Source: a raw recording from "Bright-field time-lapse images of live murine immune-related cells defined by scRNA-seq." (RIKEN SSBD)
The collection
Single live mouse cells were filmed in bright field (Nikon Ti2-E, 20x objective), then isolated by an automated cell picker and profiled by single-cell RNA sequencing, which gave each cell its type. One set covers three cell lines; the other, including this movie, covers primary peripheral blood mononuclear cells (CD4+ T, CD8+ T and B cells).

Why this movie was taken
It is one of many recordings pairing a live cell's appearance with its sequenced type, and was not chosen for any event. It shows one primary CD8+ T cell, with no label or reporter; grey levels are optical contrast and depend on focus. There are 30 frames, 1 min apart, 0 to 29 min, in one focal plane. The field is 32 x 32 µm, enlarged 4x (bicubic) from 100 x 100 pixels to 0.08 µm per pixel, so fine detail is limited; contrast is fixed. The crop appears to be re-centred on the cell (inferred), so travel across the dish cannot be read. No treatment, stimulus or control is recorded; medium, temperature and substrate are unknown.

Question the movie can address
What do the cell's outline, size and internal texture look like over 29 min, and do they change?

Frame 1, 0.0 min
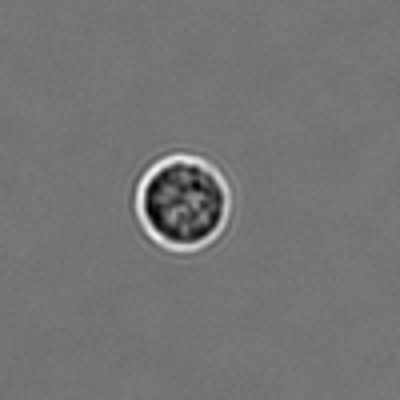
A CD8+ T cell is the precursor of the killer lymphocyte, circulating in blood until its receptor meets peptide on MHC class I. In a resting cell, a large nucleus packed with condensed chromatin fills most of the volume, leaving a thin rim of cytoplasm with a few mitochondria and lysosomes. Beneath the membrane, cortical actin, tied to it by ERM proteins, holds the cell round and supports short microvilli, too fine to resolve here. Chemokine or antigen signals are known to loosen this cortex within minutes, so the cell polarises, crawls or spreads. The recording asks whether this cell's outline, size and texture hold steady or change over 29 min, before sequencing identifies it.

At the start the cell is rounded and unpolarised, with no leading edge, uropod or bleb. It measures about 6–7.5 µm across, depending on where the edge is taken within the bright refractive rim, which fits a small, unactivated lymphocyte better than an enlarged blast. The smooth, unbroken outline suggests an intact membrane under even cortical tension. A slight notch in one side may be a small surface fold. The mottled interior probably combines clumped chromatin with overlying organelles, but without a label, and with contrast dependent on focus, I cannot assign individual spots.

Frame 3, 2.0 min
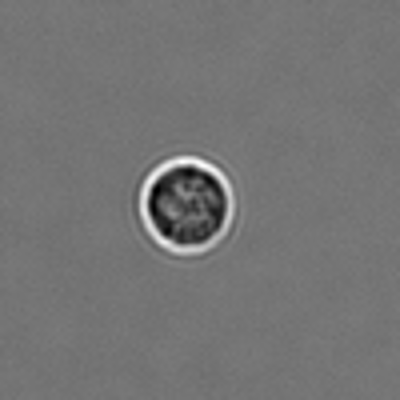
The T cell keeps its resting shape while it travels and its interior pattern is redrawn. The outline stays round, the dark interior holds at about 6.1-6.2 µm, and no leading edge or bleb forms, so the cortex is still holding the cell round. Even so, the faint fixed background slides past it by about 7 µm, roughly one cell diameter, each minute. An unpolarised cell is unlikely to crawl, so it is probably loosely attached and carried by gentle flow, convection or a slope.

Inside, the light and dark patches differ at each minute, and by 2 min a broad paler area lies to one side, with finer mottling elsewhere. Interphase chromatin generally shifts only a fraction of a micrometre per minute, so wholesale chromatin remodelling is an unlikely cause. Spinning flat in the image plane is also unlikely, because no such turn brings the patches back into register. Rolling is the likeliest cause: without slipping, 7 µm of travel would turn this cell by about a third of a revolution, bringing new nucleus and cytoplasm into focus. Organelle movement or slight focus drift could contribute.

The initial notch does not persist in place, as expected of a shallow undulation or a fold carried round by rolling.

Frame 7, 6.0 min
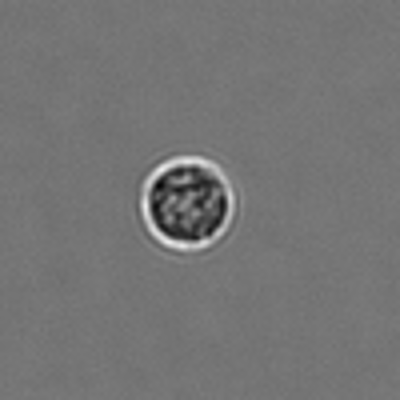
The T cell remains rounded, with the cortex still resisting any lasting deformation, while it keeps moving over the dish. The outline flexes only slightly from minute to minute, the interior stays about 6.1-6.2 µm across, and no leading edge or uropod forms. The cell nevertheless shifts about 4-7 µm per minute against the background, on much the same heading. Travel without polarity fits a loosely attached cell being carried or rolled better than crawling, and gives no sign of activation.

At 4 min a dark dot under 1 µm across sits just outside the membrane, where the rim is locally disturbed, and it is gone a minute later. It could be a brief protrusion or small bleb, a vesicle, or a drifting particle, and one frame cannot decide.

The interior pattern keeps changing. From 2 to 3 min the pale area and dark edge patches partly persist, but by 6 min a dark band crosses near one edge above finer mottling, and the rim beside it is faint. Partial persistence over one of the shorter steps fits intermittent rolling or slipping, though organelle movement, a surface fold and focus drift remain possible.

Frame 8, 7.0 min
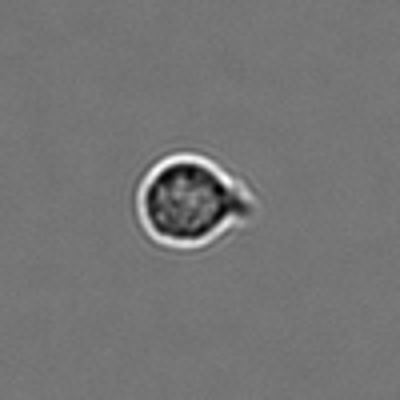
The T cell breaks its symmetry: within a minute the round body becomes a teardrop, with a narrow projection reaching about 2 µm past the former outline. Both flanks taper straight into it and its dark core is continuous with the cell interior, so this is cytoplasm pushed or drawn out, rather than a particle stuck outside. The main body stays about the same size, which argues against swelling.

The cortex has probably yielded locally, through actin polymerisation pushing outward or actomyosin contraction squeezing cytoplasm into a weak spot. A simple bleb would more likely look like a smooth dome on an otherwise round cell. The tapered "hand-mirror" form is known in polarising lymphocytes, but the projection could be a leading pseudopod or a uropod: the cell shifted about 8 µm during this minute, and the projection points almost square to that path, so travel does not decide. A tether to the substrate is also possible.

The sustained "resting" reading no longer holds for shape, although shape change alone does not show antigen activation.

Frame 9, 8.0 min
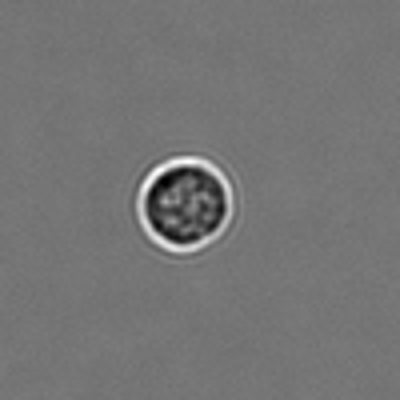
The T cell has lost its projection within a minute and is round again, with a continuous rim where the teardrop's tip had been. The most likely reading is that the protrusion was withdrawn: actin and myosin pulled the membrane back, and cortical tension restored the sphere. In killer T cells partly depleted of Arp3, single blebs expand in about 19 s and retract in about 32 s (PMC7028084), so a bleb could come and go between frames. Exploratory pseudopods in lymphocytes can be as brief, so the speed does not settle which this was.

The body's diameter is unchanged within error. The cell moved only about 5-6 µm in this minute, so a piece left on the dish should still be in view, and none is, which makes shedding less likely. The interior mottling is again rearranged, so the cell may instead have rolled, turning the projection out of the focal plane.

The return to round weakens the 7-min suggestion of polarisation: a uropod or leading edge in a crawling cell usually lasts for minutes. One brief excursion fits spontaneous cortical activity better than commitment to migration.

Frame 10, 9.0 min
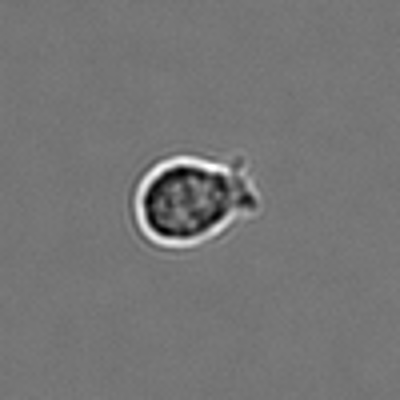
The T cell polarises again, and more elaborately: within a minute its round body becomes an oval, tapering toward one end that carries an irregular, fan-like projection about 2 µm long. The projection has a dark knob under about 1 µm across, a paler web beside it and a small faint spur. The bright rim breaks up there but stays smooth around the rest of the cell, so the cortex has probably yielded at one pole only.

The pale, ragged form suggests thin, ruffled membrane pushed out by branched actin, as in a lymphocyte's leading edge, more than a smooth pressure-driven bleb. The cell shifted about 4-5 µm in this minute and the fan lies on the forward side of that path, roughly 55° off its line, which mildly favours a leading ruffle over a trailing uropod. Attached debris could explain the knob or spur, but not the elongated body. Apoptotic blebbing is less likely, with no shrinkage or blebs elsewhere.

This second excursion weakens my 8-min reading of a single brief event: the cell is repeatedly deforming, though neither stable migration nor activation is shown.

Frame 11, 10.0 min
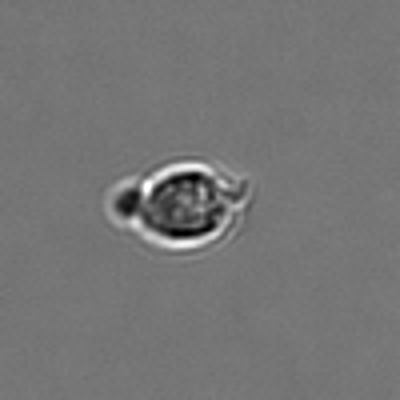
The T cell now deforms at two poles at once: a new smooth, dark-cored lobe about 2 µm across bulges from the formerly rounded end, while the ragged fan at the other end has become a thin, curved hook. The main body is slightly slimmer, so cytoplasm was probably squeezed into the lobe while the stiff nucleus stayed behind a narrow neck.

The cell shifted about 9-10 µm against the background in this minute, with the hook end forward and the lobe behind. The hook is therefore more likely a remnant of a leading ruffle, and the lobe a forming uropod, squeezed out by contraction at the rear. In other CD8+ T cells of this collection a similar rounded knob usually trails the moving body. The smooth dome also fits a bleb pushed through a locally weak cortex. Because this cell also travels while round, movement alone does not prove that these are a working front and rear.

The 9-min case against apoptosis is weaker, since a second bulge has appeared, though the rounded body remains otherwise intact without marked shrinkage. An attached particle could mimic the lobe, but would explain the body's reshaping less well.

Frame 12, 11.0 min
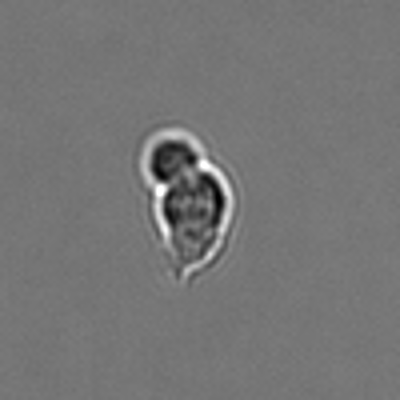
The T cell now looks organised along one axis: the lobe has swollen from about 2 to 3.5 µm across its dark core, while the opposite end has drawn into a taper with a thin tip. The body between them is narrower, so cytoplasm has probably flowed from body to lobe, driven by actomyosin contraction. The neck has widened and the interiors look continuous, which argues against an attached particle.

The cell shifted about 8 µm in this minute with the tapered end on the forward side and the lobe behind. The lobe is therefore more likely a rear swelling or uropod than a broad advancing front, and the taper a narrow leading end or a hook still drawing in. In crawling lymphocytes the nucleus can be pinched at such a waist, but I cannot place it here. The cell also moves while round, so it may be partly carried, and a lobe this wide could still be a large bleb that happens to face backward.

The axis has turned by roughly a quarter turn. The cell may have pivoted, or replaced one lobe with another between frames. Coordinated bipolar shape makes apoptotic blebbing less likely, without excluding it.

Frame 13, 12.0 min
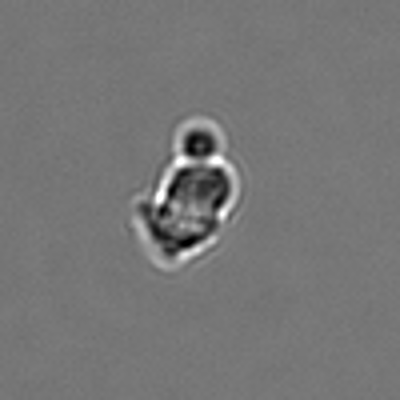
The T cell appears to pull back its large lobe while spreading its opposite end. The lobe's dark core drops from about 3.5 to 2.4 µm, and a bright refractive band now crosses the neck where the interiors looked continuous. The tapered end has become a broad, angular skirt with a thin side flap, and paired notches form a second waist above it. Actomyosin has probably squeezed cytoplasm out of the lobe and narrowed its neck, while actin polymerisation flattens and spreads the far end.

The cell shifted about 9 µm in this minute, again with the lobe behind and the skirt on the forward side. A broad, ruffled end leading and a knob trailing is the usual layout of a crawling lymphocyte, so the skirt is probably the front and the knob a uropod. If it is one lobe, it has lasted at least 2 min, longer than the roughly 50-s bleb cycle measured in Arp3-depleted T cells (PMC7028084). The cell may also be partly carried along, since it moves while round.

The round, nearly separated knob could also be a bleb or an apoptotic body about to detach, but the organised spreading opposite favours active motility. Neither separation nor death is shown.

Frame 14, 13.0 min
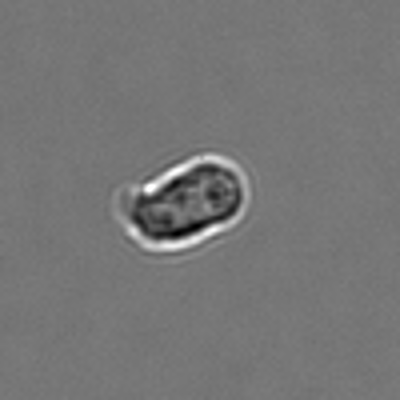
The T cell has resolved its two waists into one smooth, elongated body, about 9 µm by 4.5-5 µm across the dark interior, with a thin, pale flap at one end. The knob is gone, and body and knob together held roughly the volume of the present oval, so its contents have probably flowed back as the neck widened and cortical tension smoothed the body. The cell moved only about 6 µm in this minute, so a knob dropped on the dish should still be in view, and none is. That weakens the 12-min possibility of an apoptotic body about to detach.

The faint flap reaches about 1-1.5 µm beyond the dark body, and the bright rim is interrupted only there. It could be a thin, actin-driven lamella or a retracting remnant of the skirt. The long axis now lies almost across the cell's path in this minute, so neither end clearly leads and the front-rear order seen at 12 min has been lost or is being rebuilt. The flap lies near the earlier side flap, so the axis may have turned because the cell selected that protrusion, rather than because the whole body pivoted.

Dark spots inside could be organelles or chromatin clumps, and cannot be identified.

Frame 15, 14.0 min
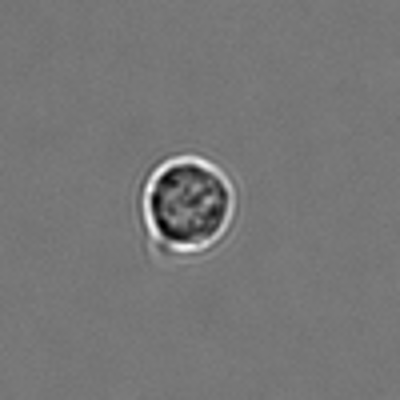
The T cell rounds up again: within a minute its elongated body becomes nearly spherical, with a dark interior about 6 µm across, as at the start. An oval 9 µm by 4.5-5 µm holds roughly the volume of a sphere this size, so the cell has probably redistributed its contents without losing any, with cortical actomyosin tension pulling the membrane in. An elongated cell tipped on end could also look round, but should measure only 4.5-5 µm across. The cell shifted about 12 µm during the same minute, so rounding up did not stop its travel.

Rounding is not quite complete. A faint flap still reaches about 1-1.5 µm beyond the body, interrupting the rim at one point on the flank relative to that path. It may be the 13-min flap carried round as the cell turned, or a new thin protrusion.

This second, almost complete recovery, after several minutes of deformation, makes progressive apoptosis less likely. It also suggests that polarity here is transient, without stable commitment to a front and rear. The interior is finely mottled again, as expected if the nucleus has rounded or turned.

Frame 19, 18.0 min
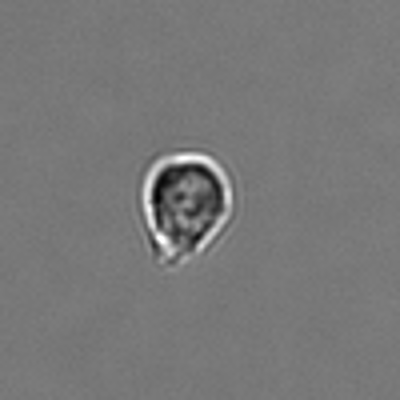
The T cell completes its rounding, stays unpolarised for about two minutes, then deforms for a third time. By 15 min the last flap has gone, and at 16 min the cell is still round at its starting size, so cortical tension again holds a sphere. It is at rest only in shape: while round it shifts about 10 µm per minute on a steady heading. Rounded T cells generally do not crawl (PMC7028084), so it is probably carried or rolled along.

At 17 min the rim is disturbed at two small spots. By 18 min the cell is a teardrop, tapering to a ragged tip on the side of one of those spots. That spot may be where the cortex first weakened or actin began to assemble, although the cell could have turned in between. The body narrows slightly as the tip extends, which fits cytoplasm shifting into the taper without swelling. The uneven, broken-rimmed tip resembles the 9-min fan and suggests actin-driven membrane ruffling more than a smooth bleb. It points to the flank of the cell's path, so a uropod or an adhesive tether remains possible.

Full recovery followed by renewed deformation fits repeated bouts of cortical activity better than progressive apoptosis. The trigger is unknown.

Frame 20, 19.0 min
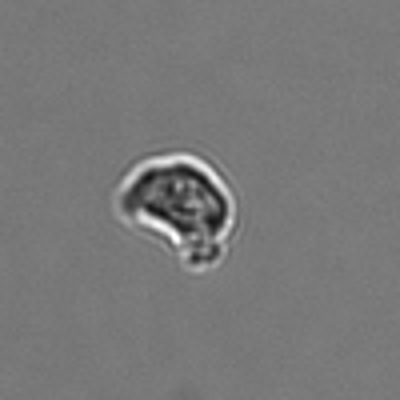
The T cell extends its third deformation into a bent, two-ended shape. Within a minute the teardrop becomes a curved body about 8 µm long and 4.5-5 µm across its dark interior, and the ragged tip is replaced by a lobed knob about 3 µm wide on a short neck. Lengthening with narrowing fits redistributed contents rather than swelling. Actomyosin contraction probably squeezed the body, perhaps more strongly along its concave flank, though adhesion at the ends could also bend it.

The opposite end tapers to a blunt tip where the bright rim fades, as expected if the cell is thinning there. The cell shifted about 12 µm in this minute, with the knob on the forward side and the tapered tip behind. A knob at one pole can look like a uropod, but this one leads, so a ruffled front or a cluster of blebs is the better reading, and the thin tip is more likely a trailing end than an advancing lamella. A side-on uropod remains possible if the cell is being carried rather than crawling.

The knob's two submicrometre dark spots could be organelles or membrane folds. It remains joined to the body, so fragmentation is not shown.

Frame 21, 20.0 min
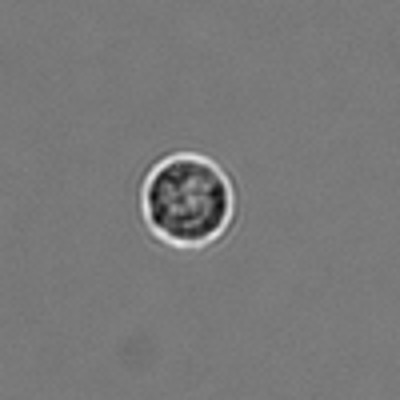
The T cell abandons its two-ended shape and is round again within a minute, its third recovery. The knob, neck and tapered tip are all gone, and an unbroken rim encloses a dark interior about 6.1 µm across. The bent body and knob together would hold roughly this volume, so the cell has probably drawn the knob's contents back while cortical tension restored the sphere. Local loss of adhesion or of actin-driven protrusion could have let this happen quickly.

So brief a shape was not a stable front and rear. The faint blurred patch well away from the cell was already partly in view, so it is unlikely to be the shed knob. It has shifted together with the rest of the faint background, which marks it as a fixed object and the cell as the thing that moved, by about 6 µm toward the knob's side. That is about half the previous minute's step, so the knobbed shape may have been anchored or slowed, although earlier steps also vary this much.

Repeated, complete recovery favours reversible cortical activity over progressive apoptosis.

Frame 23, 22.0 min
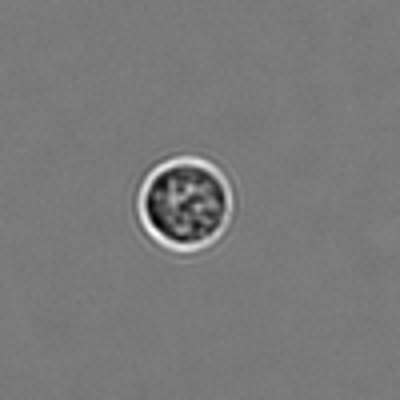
The T cell stays round for at least two minutes after its third recovery, so cortical tension is again holding a stable sphere. The dark interior stays about 6.1 µm across, and the slightly flattened stretch of edge seen at 20 min has smoothed out. This suggests that the membrane drawn in from the knob and tapered tip has been taken up, probably into microvilli and small folds below resolution. No lasting swelling, shrinkage or blebbing followed the deformations, as expected of a viable cell.

The pause is one of shape only. The distant blurred patch slides to the edge of view by 21 min and is then left behind, in step with the background, and the cell shifts about 12 and 11 µm in these two minutes. A smooth sphere moving this fast is probably being carried or rolled, since rounded T cells generally do not crawl (PMC7028084). A brief unseen polarised phase between frames cannot be excluded.

The interior mottling still changes each minute while the outline holds, which again fits rolling, with organelle movement or focus drift possible. As at 15-16 min, this may be only an interval between bouts of deformation.

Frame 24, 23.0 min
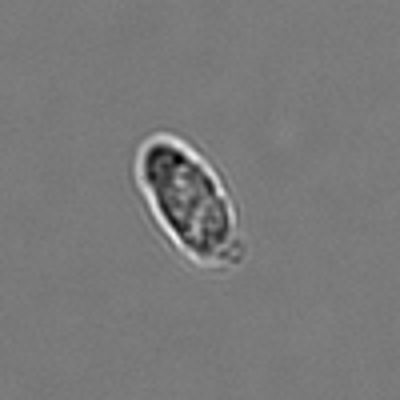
The T cell ends its pause and polarises for a fourth time: within a minute the sphere becomes an oval about 9.5-10 µm by 4.5 µm across its dark interior, with a small ragged appendage at one pole. That oval holds roughly the volume of the preceding sphere, within about 10%, so the cell has redistributed its contents, probably through actomyosin contraction along the flanks, with unfolding microvilli and small folds supplying the extra membrane.

The appendage reaches about 1.5-2 µm out, as small dark spots around a paler centre, and the bright rim breaks up only there. The cell shifted about 11 µm in this minute, almost exactly along its long axis and with the appendage in front. Like the 9-min fan, it is therefore probably ruffled membrane or a cluster of tiny blebs at a leading end, with the smooth, blunt end behind. A uropod is less likely in that position, though travel while round means the cell may be partly carried. Attached debris would not explain the elongation.

Slight indentations on both flanks may mark uneven cortical contraction or the nuclear edge. The 22-min calm was therefore only a pause, and the cell remains able to deform.

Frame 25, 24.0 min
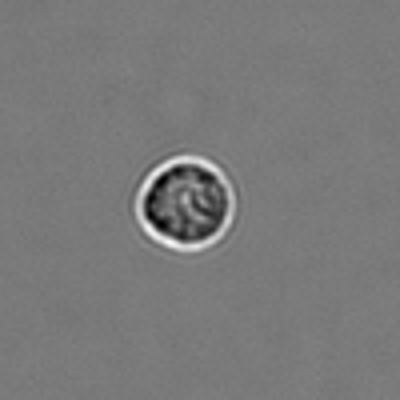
The T cell gives up its fourth deformation within a minute and is round again, so this whole excursion lasted less than two minutes, about as briefly as the one at 7 min. The dark interior averages about 6.2-6.3 µm across, roughly the volume of the 23-min oval within measurement error. An oval tipped on end would appear only about 4.5 µm wide, so the cell has probably truly rounded, with cortical tension drawing its ends in. It shifted about 9 µm meanwhile, so losing its polarity did not halt its travel.

The ragged appendage has vanished along with the elongation, leaving no visible fragment, although one dropped on the dish should still be in view. This favours retracted membrane over attached debris. A front that disappears this fast was not a stable leading edge. A slightly flattened, indented stretch of edge remains, perhaps where the cortex is still relaxing, as after the third recovery.

Curved, parallel bands now cross one half of the interior. They could be folds in the surface membrane or nuclear envelope left by rapid rounding, but optical fringes from out-of-focus structures remain possible.

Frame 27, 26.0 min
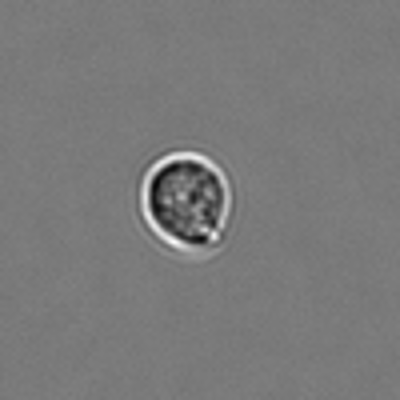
The T cell rounds fully, then begins a fifth, so far mild, deformation. At 25 min cortical tension has smoothed most of the flattened edge and the dark interior is about 6.2 µm across, but the rim is disturbed at two nearly opposite points. By 26 min the body is egg-shaped, roughly 7 by 5.7 µm, drawn toward a corner where the rim is broken by a bright spot under about 1 µm, with a faint pale fringe beside it.

The cell shifts about 10 µm in each of these minutes, and the corner lies on the forward side of its path, as the ragged appendage did at 23 min. The fringe could therefore be a thin leading lamella, and the spot a membrane fold, tiny bleb or attached particle.

The 17-18 min sequence was similar: small rim disturbances, then a taper near one of them. That modestly supports local cortical weakening or actin assembly preceding polarisation, although the corner lies about 30-40° round from the nearer disturbance, so the cell may have turned or used another site.

The curved bands seen at 24 min have given way to fine mottling, so they were transient folds, structures carried out of focus, or optical fringes, and not lasting nuclear damage.

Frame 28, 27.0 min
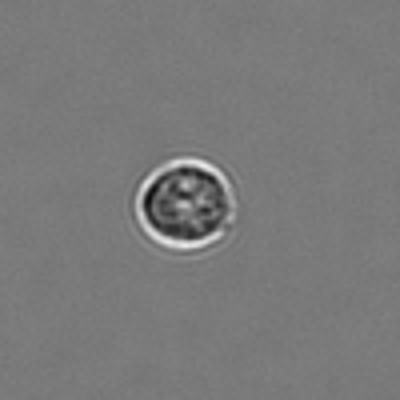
The T cell relaxes its fifth deformation before it becomes a full elongation. The corner has been drawn in and the egg shape is now a blunt oval, about 6.6 by 5.9 µm across the dark interior, with roughly the same estimated volume. Cortical tension has probably pulled the small taper back, and the pale fringe beside it is gone, as expected if it was a thin lamella that retracted.

Recovery is incomplete at one place: the rim is faint and broken over a short arc, with a small pale spot and a dark dot, about 25° round from the former corner. This could be the same weak cortical patch or membrane fold, carried round by a slight turn, or a new site of actin assembly. An attached particle remains possible.

The 26-min deformation therefore looks abortive so far, which weakens the idea that a local rim disturbance reliably leads to polarisation. The interior mottling is coarser and rearranged, again consistent with turning or a focus change.

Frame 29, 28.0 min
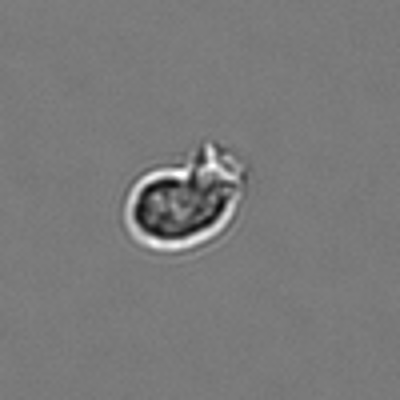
The T cell polarises fully again, so my 27-min reading of an abortive fifth deformation was premature: that was a brief relaxation before a stronger one, or a separate bout followed. Within a minute the blunt oval becomes a bean-shaped body about 7.5-8 by 4.5-5 µm across its dark interior, with a ragged, fan-like projection about 4 µm wide at its base and reaching 2.5-3 µm out.

The fan's branching pale ridges and dark, pointed edges suggest several thin membrane folds raised by branched actin, more than smooth, pressure-driven blebs. The narrower body fits actomyosin squeezing cytoplasm toward the fan, while the unbroken rim elsewhere shows that the cortex still holds. The cell shifted about 12 µm in this minute with the fan on the forward side, as at 9 and 23 min, so a leading ruffle is the best reading. A cluster of small blebs remains possible, and a retracting uropod is less likely there.

The fan lies roughly 60-75° round from the 27-min rim break, so either the cell turned or that site did not predict where protrusion would form.

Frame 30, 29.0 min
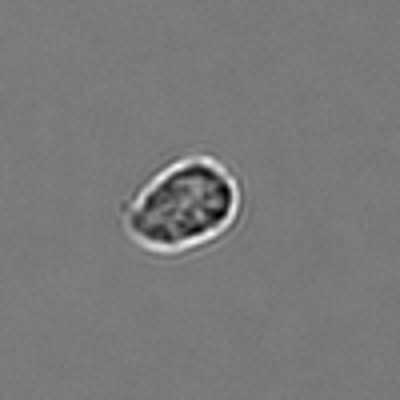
The T cell withdraws its large fan within a minute but stays elongated, so membrane retraction is not followed by full rounding this time. The body is egg-shaped, roughly 8 by 5 µm across its dark interior, close to its earlier volume, and no fragment is visible. Cortical tension has probably smoothed the ruffled pole into a blunt end. The opposite end narrows, with a faint, broken rim and a submicrometre dark spot just outside it. The cell shifted about 12 µm in this minute with the blunt end forward, so the long axis has kept its direction and the narrow end trails. That end may be a small uropod or a retracting tail, though a membrane fold or attached debris is possible.

The recording therefore ends in mid-deformation. Over 29 min, about five bouts of shape change alternate with rounding, without lasting swelling, shrinkage or fragmentation. Meanwhile the cell travels about 240 µm along a nearly straight path, speeding up from about 6 to 11 µm per minute, whether round or deformed. That favours a viable cell with dynamic actomyosin and unstable polarity, probably partly carried along; it shows neither self-driven directed migration nor antigen activation.

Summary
A circulating CD8+ T cell is held round by a contractile actin cortex around a large nucleus. Where the cortex weakens, or branched actin pushes outward, cytoplasm and membrane can protrude; contraction then restores the sphere. This mechanism is known from other lymphocytes and inferred here, since nothing is labelled.

From 0 to 6 min this cell stayed round, its dark interior about 6.1-6.2 µm across. It then deformed in about five bouts:
- a teardrop at 7 min
- a fan, lobe and elongated body at 9-13 min
- a taper and a bent, knobbed body at 17-19 min
- an oval with a ragged appendage at 23 min
- fluctuating deformation from 26 min, including a large fan at 28 min, unfinished at 29 min

It rounded at 8, almost completely at 14, and again at 20 and 24 min, often within one frame. Throughout, it travelled: against the faint fixed background it covered about 240 µm in a nearly straight line, at about 6 µm per minute early and 11 late. It moved while round too, when T cells generally do not crawl (PMC7028084), so it was probably at least partly carried or rolled. No fragment or lasting swelling or shrinkage appeared. Reversible cortical activity therefore fits better than progressive apoptosis; self-driven migration and antigen activation are not shown.

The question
The movie answers partly: clearly for outline, approximately for size, poorly for texture. The outline changes repeatedly between a smooth sphere (0, 20-22 min) and tapered, lobed or elongated forms with ragged appendages (9-13, 18-19, 23, 28-29 min). Size shows no clear trend: when round, the interior stays at about 6.0-6.3 µm, and the elongated 13- and 23-min bodies enclose the same estimated volume within about 10%, assuming a symmetrical body. The interior is always mottled and rearranges every minute, even while the cell is round (0-2, 21-22 min). Turning the image does not restore the pattern. Rolling out of the plane is likely, since the round cell moves about one diameter or more per minute, but organelle movement and focus drift cannot be separated, so texture change cannot be assigned to chromatin or organelles.

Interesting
1. The cell alternates between a round shape and deformation while travelling steadily. Polarity may switch on spontaneously but fail to stabilise, perhaps without adhesion or chemokine. The alternation and the travel are clear, the cause a guess; neither drift nor crawling is excluded. Filming actin and myosin reporters every few seconds on inert and ICAM-1-coated surfaces, with and without CCL21, beside inert beads that report flow, would test it.

2. Protrusions differ by position. Ragged forms lay on the forward side (fans at 9 and 28 min, appendage at 23 min), while the smooth lobe of 10-12 min trailed, as rounded knobs mostly do in three other CD8+ T cells of this collection. The cell may ruffle at a front and form a uropod, with blebs possible. I am moderately sure of the positions, but few bouts were seen and rolling confuses the poles. Arp2/3 and myosin inhibitors, with membrane and uropod markers in an uncropped field, would separate these.

3. The cell elongates and recovers without obvious volume change, perhaps by unfolding microvilli while the nucleus deforms. The volume estimate is rough and the membrane source a guess. Fast 3D imaging of membrane and nucleus, plus scanning electron microscopy of fixed round and elongated cells, would test it.

